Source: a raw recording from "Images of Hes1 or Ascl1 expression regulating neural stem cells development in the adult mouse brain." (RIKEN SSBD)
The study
The authors study the bHLH transcription factors Hes1 and Ascl1 in quiescent and active neural stem cells of the adult mouse brain, using luciferase fusion reporters in living slices.

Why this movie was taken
It is the one subventricular-zone recording for Luc2-Hes1; a separate movie covers Luc2-Ascl1, and brightness cannot be compared between them. A living 150 µm coronal slice is kept in collagen at 37 °C with 1 mM luciferin. A BAC reporter makes a luciferase-Hes1 fusion, so light reports Hes1 protein level; Nestin-mCherry marks neural stem cells. Four panels show one field: top left, bioluminescence (grey); top right, mCherry (magenta); bottom left, merge (Hes1 green); bottom right, transmitted light. Channel identities are inferred. The circle is the edge of the optical field. There are 38 frames, 20.1 min apart, over 12 h 26 min, with no recorded stimulus; by the protocol, imaging follows 6 h in culture. Each luminescence frame sums 19.5 min, so faster changes are averaged. Panels are 512 px wide, 0.645 µm per pixel (uncertain). Luminescence is close to camera noise and was filtered and blurred; single-frame specks are noise. Contrast is fixed; drift and overall brightness changes are uncorrected.

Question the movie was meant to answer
Where in the slice is Luc2-Hes1 light detected relative to Nestin-mCherry, and how, if at all, does it vary over time?

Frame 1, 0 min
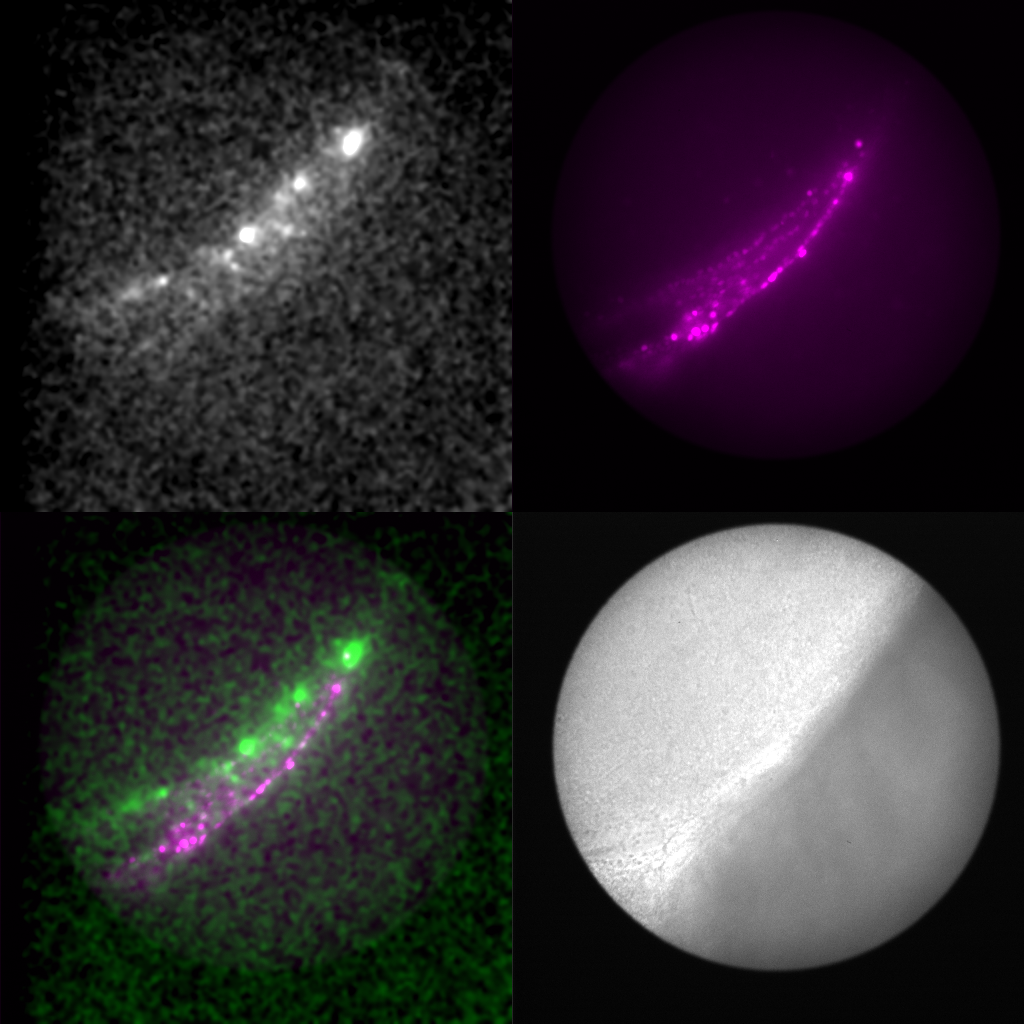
The system is a neural stem cell niche, the adult mouse subventricular zone, kept alive in a slice. In transmitted light, textured tissue meets a smooth region that is probably the ventricle. Nestin-mCherry cells follow this border as a beaded outer row, with a dense cluster at one end and a dimmer inner row deeper in the tissue. The outer row may include ependymal cells, since Nestin reporters are not always strictly stem-cell specific.

Hes1 represses Ascl1 and its own gene. In other work, this self-repression and rapid turnover of mRNA and protein make Hes1 oscillate every 2–3 h in neural progenitors. High Hes1 favours quiescence; lower, oscillating Hes1 lets Ascl1 pulse and drive activation. The movie asks which cells hold Hes1 and whether its level changes.

At the start, Hes1 protein is confined to the niche but is uneven within it. A few strong foci and a weaker haze lie mostly on the tissue side of the outer row, near the dimmer inner cells. The strongest focus overlaps an mCherry cell, whereas the brightest mCherry cluster emits little light, so Hes1 does not simply track Nestin level. Blur prevents assigning each focus to one cell, and one 19.5-min exposure cannot separate sustained from cycling Hes1.

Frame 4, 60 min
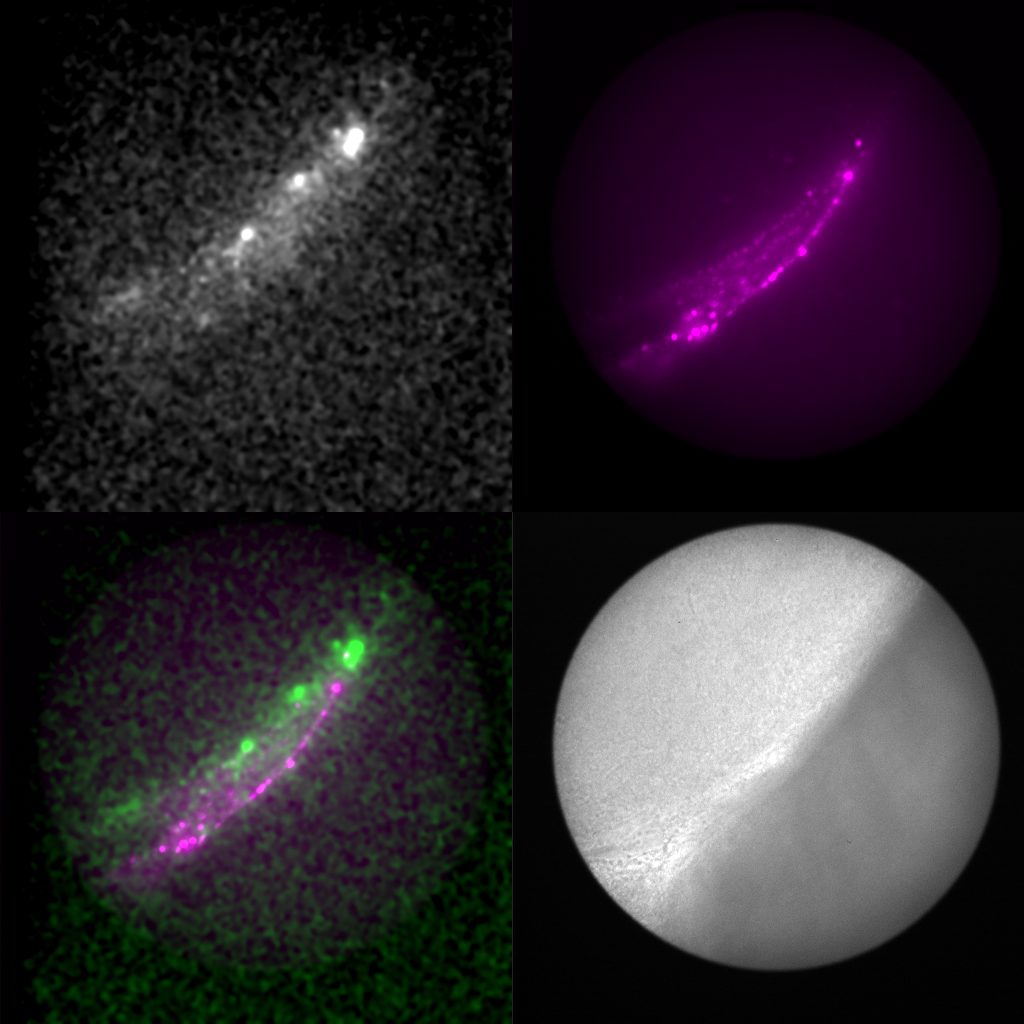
The niche cells with high Hes1 keep it through the first hour: the three strongest foci hold their places in all four exposures. In other work bHLH factors such as Hes1 have half-lives near 20 min and luciferase fusions decay similarly (PMC4523821), so these cells must still be making Hes1.

The cells may not be changing in step. The focus nearest the dense mCherry cluster shrinks steadily, to less than half its initial saturated area, as expected if Hes1 is falling there. The middle focus only dips at 20 min and recovers by 40 min. A small neighbour on the tissue side of the strongest focus is already present at 20 min and distinct from 40 min, perhaps a second cell raising Hes1. These opposite trends argue against a uniform loss of luciferin or light, but a small focal shift could mimic them, and an hour is too short to show a cycle. The strongest focus saturates the display, so changes in it could be hidden.

Among the weaker sites, one on the far tissue side, clear at 0 min, fades away within the hour. Nestin-mCherry cells stay in place, giving no sign of migration, but stable mCherry would not report rapid changes in cell state.

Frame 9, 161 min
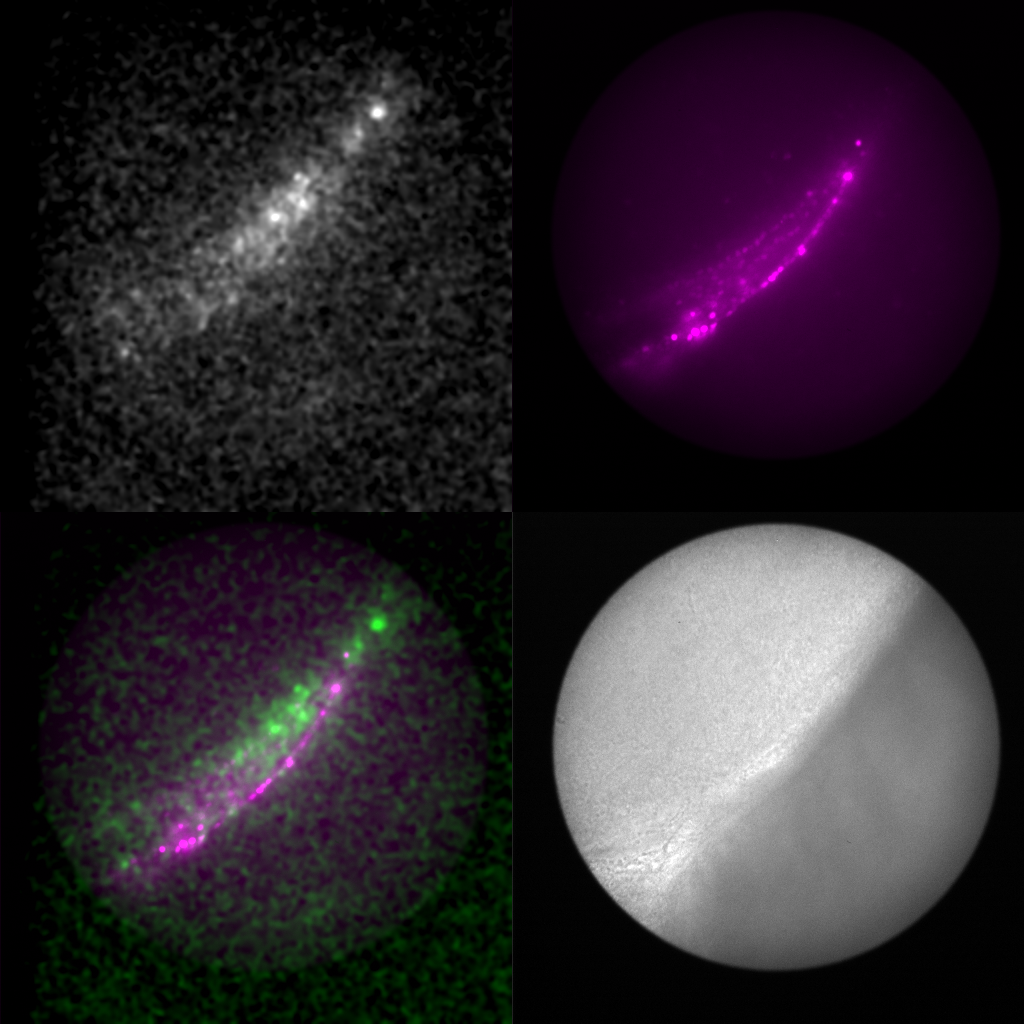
The niche cells hand over high Hes1 among themselves: individual sites rise and fall at different times while the niche as a whole stays luminous. The strongest focus saturates the display until 81 min, then fades over about an hour, resolving into two peaks about 7 µm apart at 101–121 min, and is weak now. The focus nearest the dense mCherry cluster broadens from 101 min and is lost by 161 min. Meanwhile a new site between the old middle focus and this one peaks around 101–121 min and still glows. Another, about 24 µm beyond the former strongest focus, grows from 101 min into the brightest compact focus. It coexists with its fading neighbour, which argues against one migrating cell. The dense mCherry cluster, dim at the start, gains a focus at its edge at 81 min that weakens slowly through 161 min.

The mCherry cells hold their positions within about 1 µm. The inner row softens slightly, but the mCherry cell at the old strongest site does not blur, so focus alone is an unlikely cause. An hour-long fade is slower than decay with a 20 min half-life, so Hes1 synthesis there probably tapered, perhaps by self-repression. These are unsynchronised pulses so far; oscillation remains unproven, and cell damage could also dim a focus.

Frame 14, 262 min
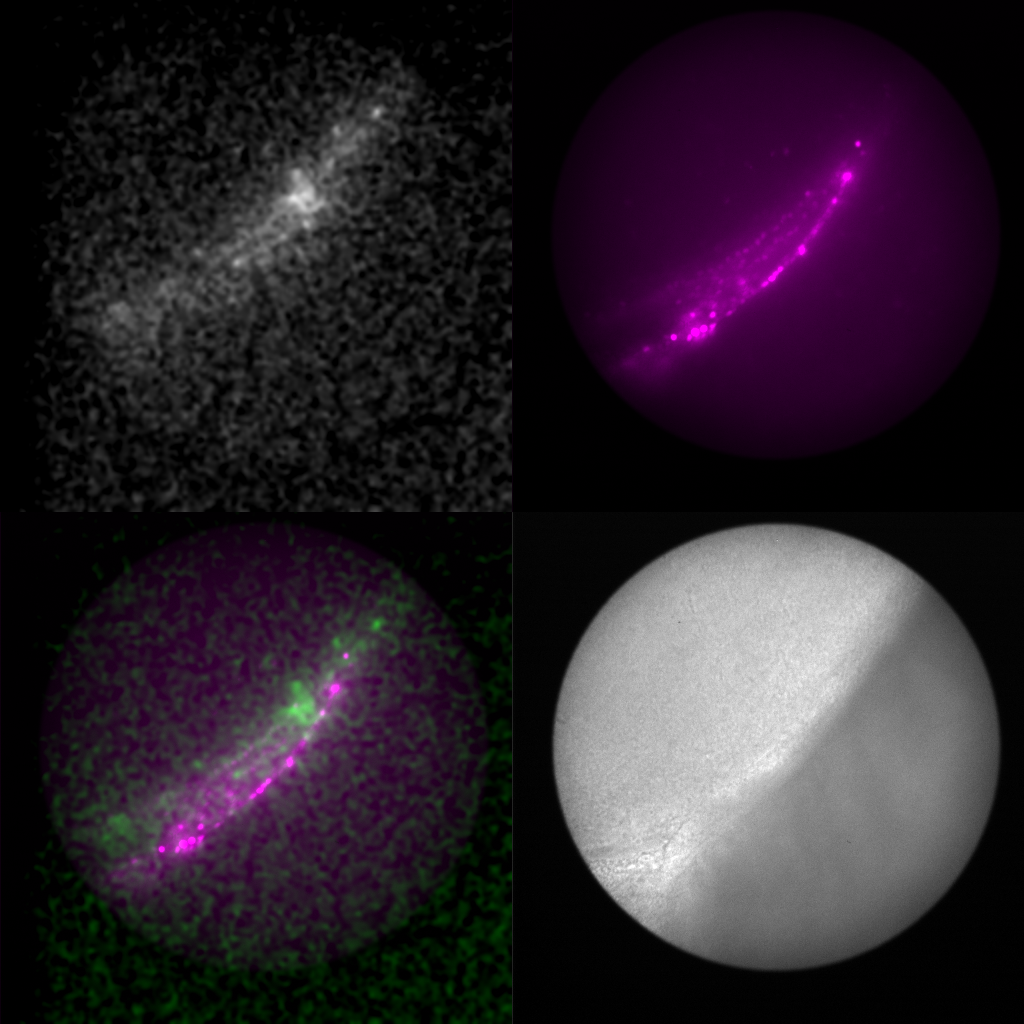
High Hes1 is concentrating in one small neighbourhood while other niche cells lose it. The isolated site that had become the brightest compact focus by 161 min stays near that level until about 222 min, then falls to roughly half by 262 min. It has therefore held high Hes1 for about 2 h and is only now coming down; the whole pulse will outlast the 2.5 h already seen, so it is at the long end for one Hes1 cycle in other work. With rapid Hes1 decay, that plateau probably needs continued synthesis, and the later decline a loss of it.

The foci midway along the niche behave differently: the one nearer the dense mCherry cluster fades by about 222 min, whereas the pair beside it stays bright as an irregular patch about 25 µm across. That is wider than one cell body, so several neighbours probably sustain Hes1 or pulse out of phase.

A weak patch also gathers at the far end, on the tissue side beyond the mCherry cluster. Much of the haze dims, and falling luciferin could contribute, but the persistent patch argues against that alone. The mCherry cells stay put.

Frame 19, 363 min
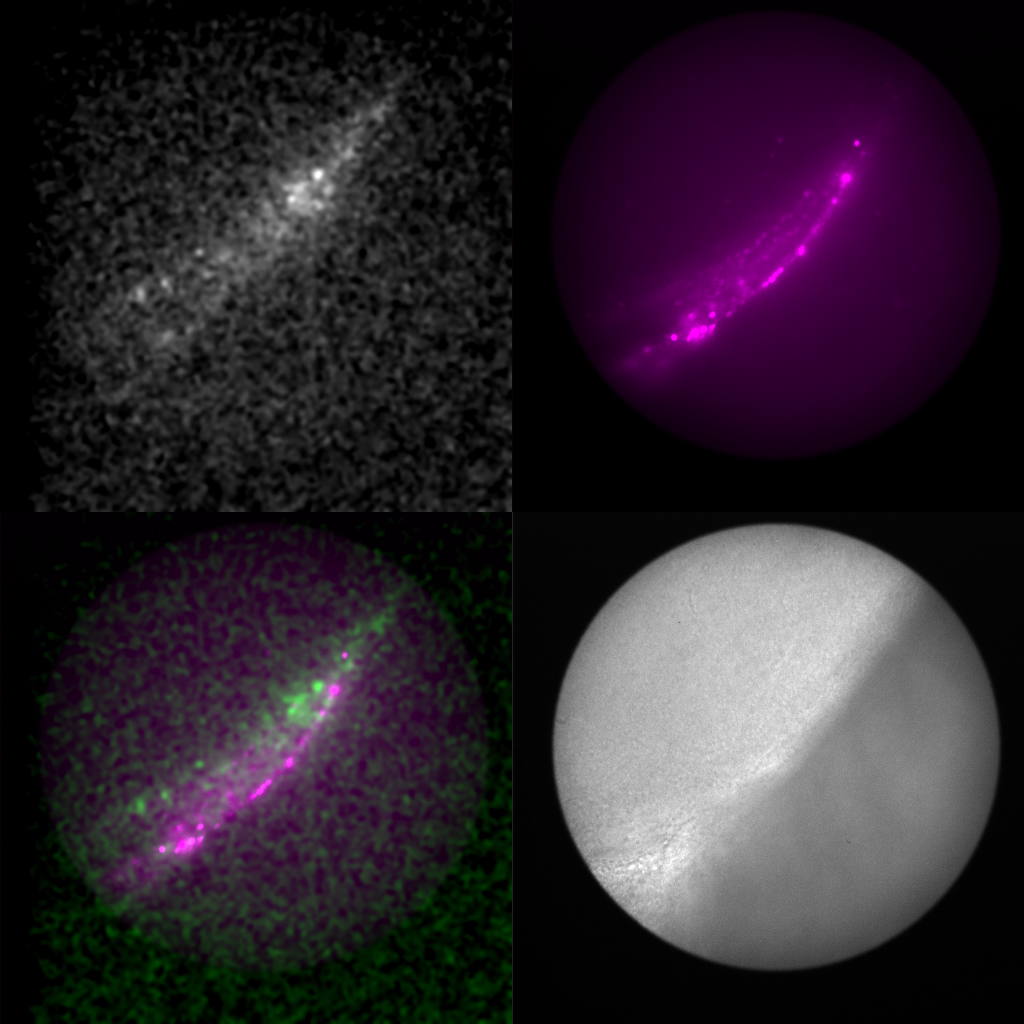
The niche cells keep high Hes1 in the same midway neighbourhood, and the broad patch now resolves into separate sites, supporting several neighbouring sources rather than one large emitter. One compact focus emerges by 282 min at the patch edge beside a bright mCherry cell, without overlapping it, and persists through 363 min. A second, about 13 µm away, is distinct at 323 min, peaks at 343 min and is weaker, though not gone, at 363 min while its neighbour stays bright. Adjacent cells, if that is what these foci are, hold Hes1 for different lengths of time. Rapid self-repression could end the shorter pulse; Notch signalling between neighbours may help set their differences, but is not tested here.

Toward the dense mCherry cluster, the weak tissue-side patch disperses and a small focus holds one position about 20 µm away from 302 to 363 min, probably another cell raising Hes1; a second appears about 17 µm from it at 363 min. Both are weak. At the opposite end, the isolated site sinks toward the haze, while the small site beside the former strongest focus, prominent at 40–60 min, brightens again and peaks at 282 min. That is a second rise at one position, but 4 h apart and not a regular cycle. The mCherry cells remain in place.

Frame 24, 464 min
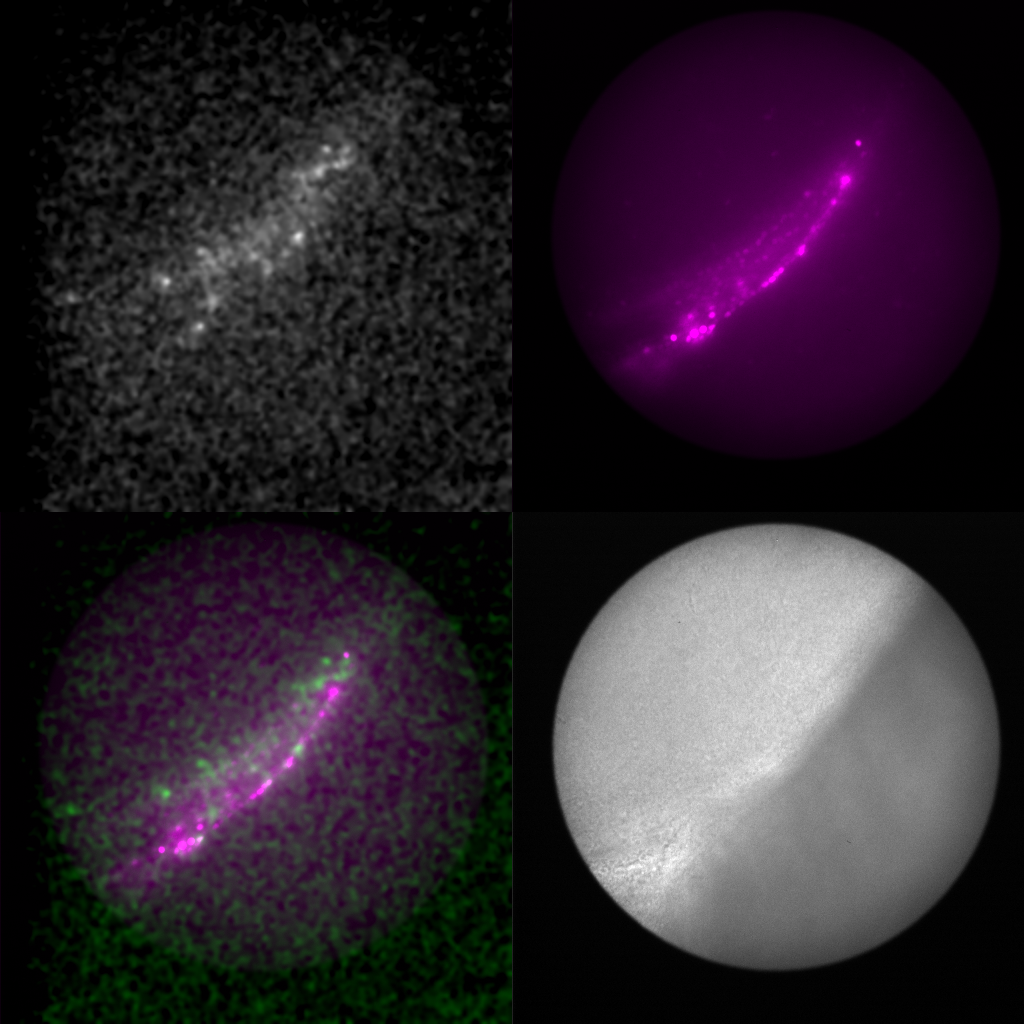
The niche cells spread high Hes1 from one dominant neighbourhood to several dispersed sites. The midway patch loses its strong core by 383 min, while foci persist or re-form along a strip reaching about 25 µm away from the dense mCherry cluster. Its compact focus dims at 383–403 min and is bright again at 444 min, a possible second rise, but about 80 min between peaks is short for Hes1 cycling and neighbours may blend into it. The isolated site beyond the last mCherry cell recovers weakly at 383–403 min and is lost by 464 min.

Hes1 now also appears over mCherry cells. A focus beside a bright outer-row cell is clear from 423 to 464 min, one coincides with an inner-row cell at 403–423 min, and another overlaps the dense cluster, brightest at 403 min and weaker afterwards. The cluster edge also glowed at 81–161 min, so a source there has probably risen twice with about 4 h of low Hes1 between. These rises argue against simple luciferin loss.

The tissue-side focus of 302–363 min fades by 403 min. The one that peaks at 423 min lies about 17 µm from it and is probably another cell; its position matches a site that was bright at 0 min, so Hes1 may have returned there after hours. The mCherry pattern stays in place.

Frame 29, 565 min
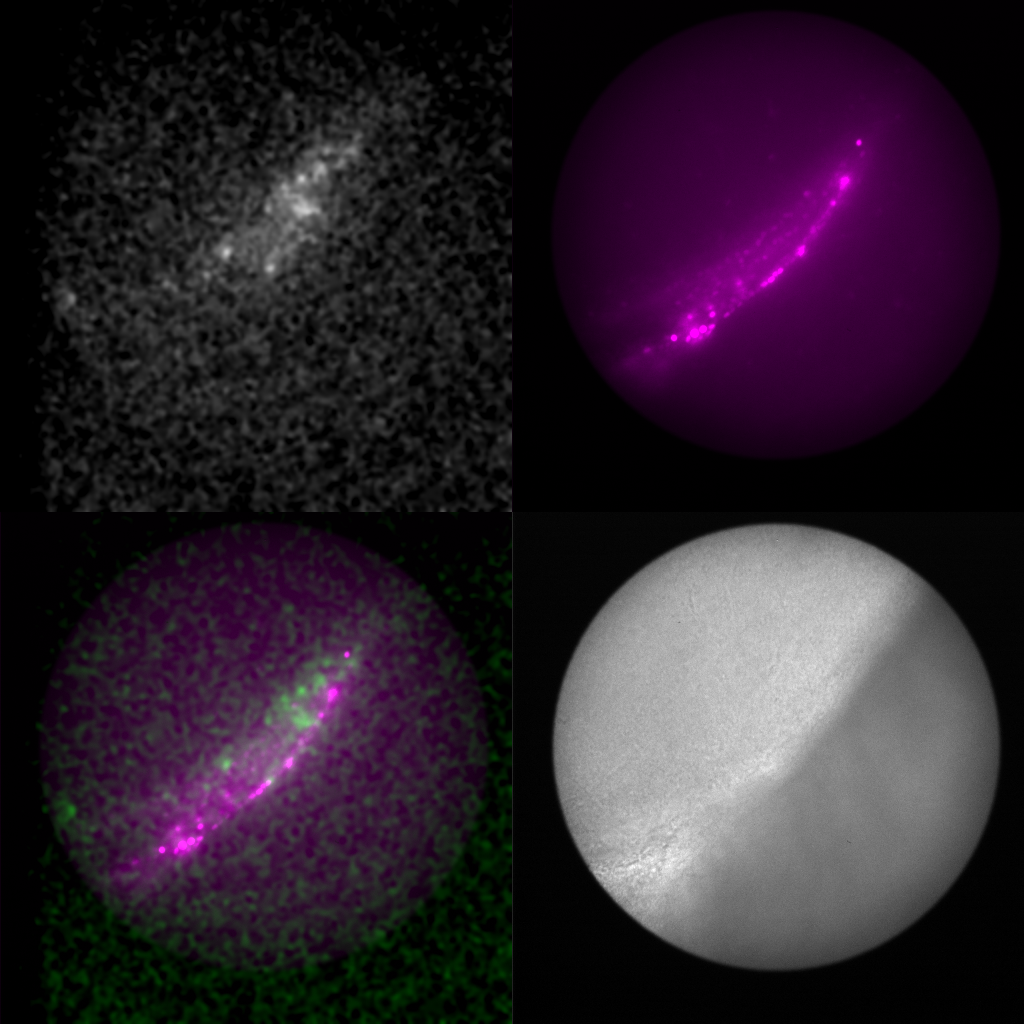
The niche cells bring high Hes1 back into one neighbourhood, so the dispersed state was temporary. Light builds in a patch on the tissue side of the outer row by 504 min, on the dense-cluster side of the earlier strip. It develops a sharp peak at 524 min, weakens slightly, then spreads over several foci by 565 min. The patch lies in or beside the midway area that lost its core by 383 min, so Hes1 may be rising again there after about 2 h. Blur cannot show whether the same cells or neighbours did this, so it does not prove a cycle.

The foci beside the bright outer-row cell and in the dense cluster weaken at 484 min and are lost by 504 min. Another outer-row focus, nearer the dense cluster, strengthens and is clear at 544–565 min. Such opposite changes, with Nestin-mCherry cells in place, again suggest locally timed synthesis and rapid Hes1 decay rather than failing luciferin. The tissue-side focus returns at 504 min, then fades.

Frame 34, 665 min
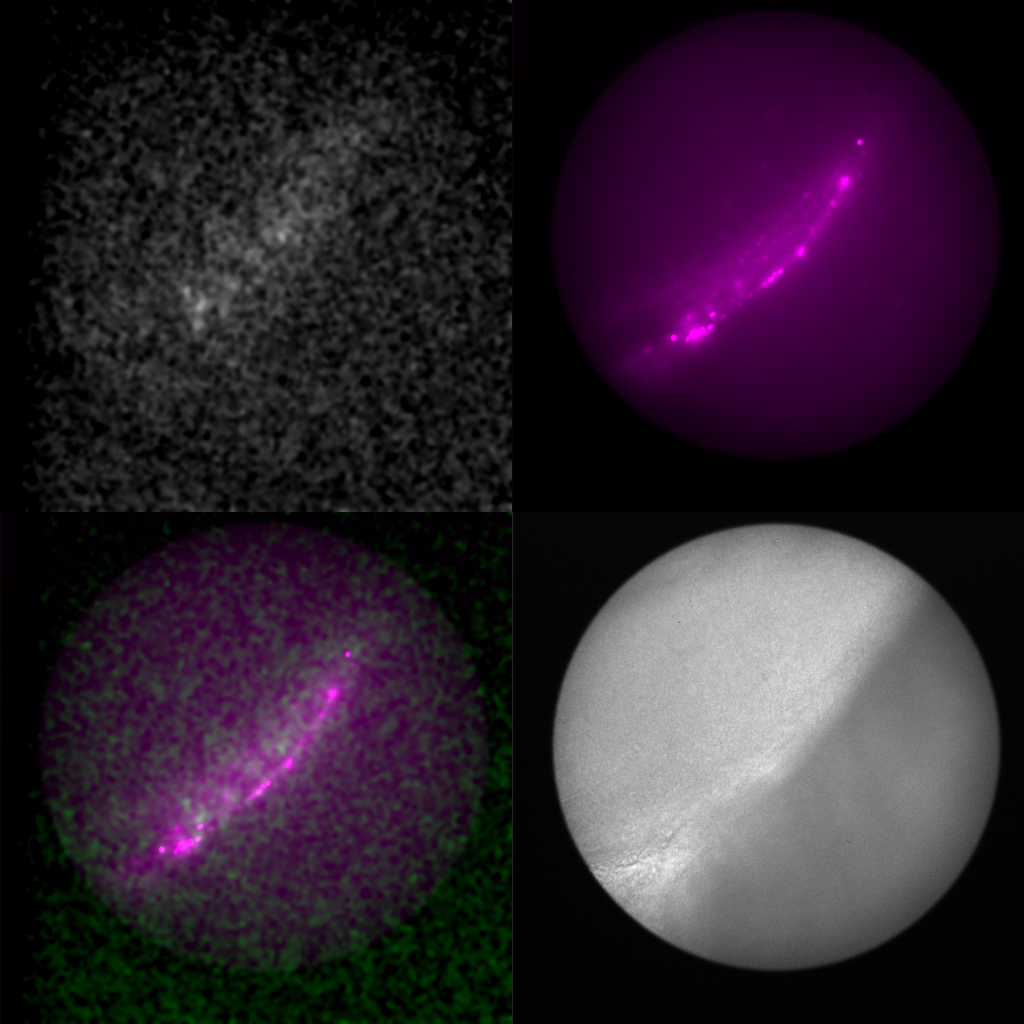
The niche cells shift high Hes1 from the midway neighbourhood to the dense-cluster end, and then their light weakens overall. At the tissue-side edge of the dense mCherry cluster, a pair of foci about 12 µm apart, absent at 565 min, appears at 585 min; the stronger peaks at 605 min, and the pair breaks into weaker spots by 645–665 min. The stronger is not the source that peaked at 403 min, but its weaker companion lies at that position within about 1 µm. Hes1 there has therefore probably risen again after falling near the noise at 565 min, some 200 min after the 403 min peak and a little beyond the usual 2–3 h cycle. Crowding and blur still leave the cell's identity open.

Midway, the several foci thin to haze, except one about 10 µm to the tissue side of a bright outer-row cell. It holds its place from 585 min and is faint by 665 min, so that source probably sustains Hes1 longer. The outer-row focus clear at 565 min weakens at 585 min and is lost by 625 min.

The opposite changes up to 605 min favour local Hes1 control. The later shared dimming is less specific: the inner mCherry cells lose about 40% of their contrast between 605 and 625 min and recover only partly, so a focus or slice shift blurs the niche just then. Falling luciferin or slice health could add to it.

